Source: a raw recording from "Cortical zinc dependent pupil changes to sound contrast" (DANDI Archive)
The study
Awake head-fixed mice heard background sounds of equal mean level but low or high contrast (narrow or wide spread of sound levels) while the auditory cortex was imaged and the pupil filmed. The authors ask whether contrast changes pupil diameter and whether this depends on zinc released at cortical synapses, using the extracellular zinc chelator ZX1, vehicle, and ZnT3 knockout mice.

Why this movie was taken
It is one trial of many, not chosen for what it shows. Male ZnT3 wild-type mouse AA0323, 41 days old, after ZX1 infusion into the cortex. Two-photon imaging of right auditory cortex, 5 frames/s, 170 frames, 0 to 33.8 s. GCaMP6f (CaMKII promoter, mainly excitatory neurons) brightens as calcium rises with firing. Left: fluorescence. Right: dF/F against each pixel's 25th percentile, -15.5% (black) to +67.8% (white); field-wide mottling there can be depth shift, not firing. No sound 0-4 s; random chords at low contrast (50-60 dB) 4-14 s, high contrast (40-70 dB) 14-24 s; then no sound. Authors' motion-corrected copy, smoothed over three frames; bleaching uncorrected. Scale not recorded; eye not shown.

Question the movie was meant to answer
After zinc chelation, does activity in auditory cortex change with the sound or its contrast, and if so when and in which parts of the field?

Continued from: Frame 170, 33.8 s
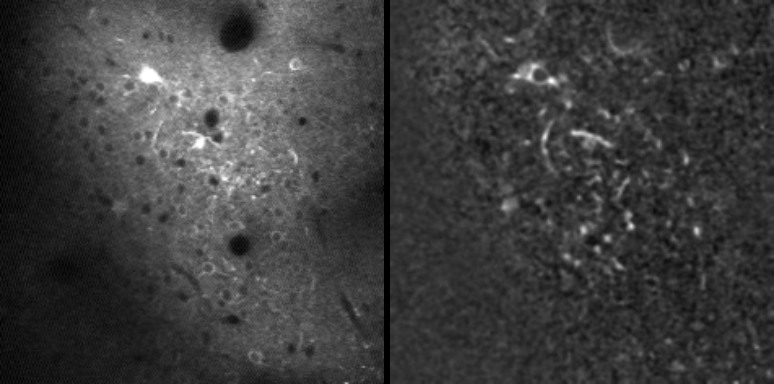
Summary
Excitatory neurons in auditory cortex receive sound-driven input through their dendrites, and calcium entry during firing brightens GCaMP6f in cell bodies and surrounding neuropil. ZX1 should be removing the synaptic zinc that normally tunes this input.

The network showed sparse activity and a few shared glows, on top of large movements of the tissue through the imaging plane. Displaced anatomy dominated at 0–1 s and 2.2 s. In steady tissue, a filled neuron and its dendrites brightened at 3.6 s, before sound, and one neuron near the right edge at 4.4 and 8.0 s. Through low-contrast chords (4–14 s) the population otherwise stayed quiet. Neuropil along the dim flank glowed diffusely from 13.8 to about 15.6 s, at 16.4–16.8 s, from 20.4 s and at 22.4–23.2 s. From about 15 s the cortex drifted to another depth, bringing arcs and vessel edges into view and strengthening a second filled neuron. At 24.0–25.4 s it swung repeatedly through depth as sound stopped, with a field-wide brightening of about 16% at 24.8 s. It settled by 27.6 s, then resumed the displaced position in silence, so the arcs do not require high-contrast sound.

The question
This movie answers only partly. The steady low-contrast frames (about 7–13.4 s) show no detectable population-wide rise. Under high contrast the flank averaged about 9% brighter than under late low contrast, and about 5% brighter than in later silence at a closely matching depth. That modest excess came in repeated glows, weak between 18 and 20 s, so it is a candidate for a contrast effect in neuropil along the dim flank and below the lower vessel. Against this, the first glow was already under way at 13.8 s, about when or just before contrast changed, and the last came nearly 9 s later. Spontaneous activity or a change of state could explain them. Any offset response is buried by displacement at 24.0–25.4 s. Single untreated trials in three other mice, one a ZnT3 knockout, also brightened around the same switch, by about 2–13%, the largest with anatomical change. This trial therefore cannot show what zinc chelation changed, and small or sparse responses could have been missed.

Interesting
1. The cortex jumps in the image that begins at 24.0 s, as sound stops, and the recorded pupil radius then rises from 72% to 87% of its pre-sound mean by 26–28 s. Movement and arousal probably rose together; in other work, whisking comes with small body twitches and is followed by dilation (PMC13326863). I am confident of the displacement, but not of its link to silence. Body video across trials, with unsmoothed timing, would test this.

2. Neuropil brightens without matching cell bodies, best seen at 13.8–15.0 and 22.4–23.2 s, while anatomy nearly holds still. Averaged over 2 s, the pupil did not dilate at either time, which gives no support to a large arousal change. Subthreshold dendritic calcium or activity in axons could cause it; I am moderately unsure, since slight focus change might contribute. Volumetric imaging with a calcium-insensitive red marker, then compartment-targeted indicators, could separate these.

3. One neuron near the right edge brightens at 4.4, 8.0 and 30.4 s with its surroundings in place, and at 24.2–25.6 s during movement. It fires probably in both sound and silence, so it need not be sound-driven. I have moderate confidence in the steady events and little in the one at 24.2–25.6 s. Many repeats with depth-corrected tracking, then targeted electrical recording, could test whether it follows sound.

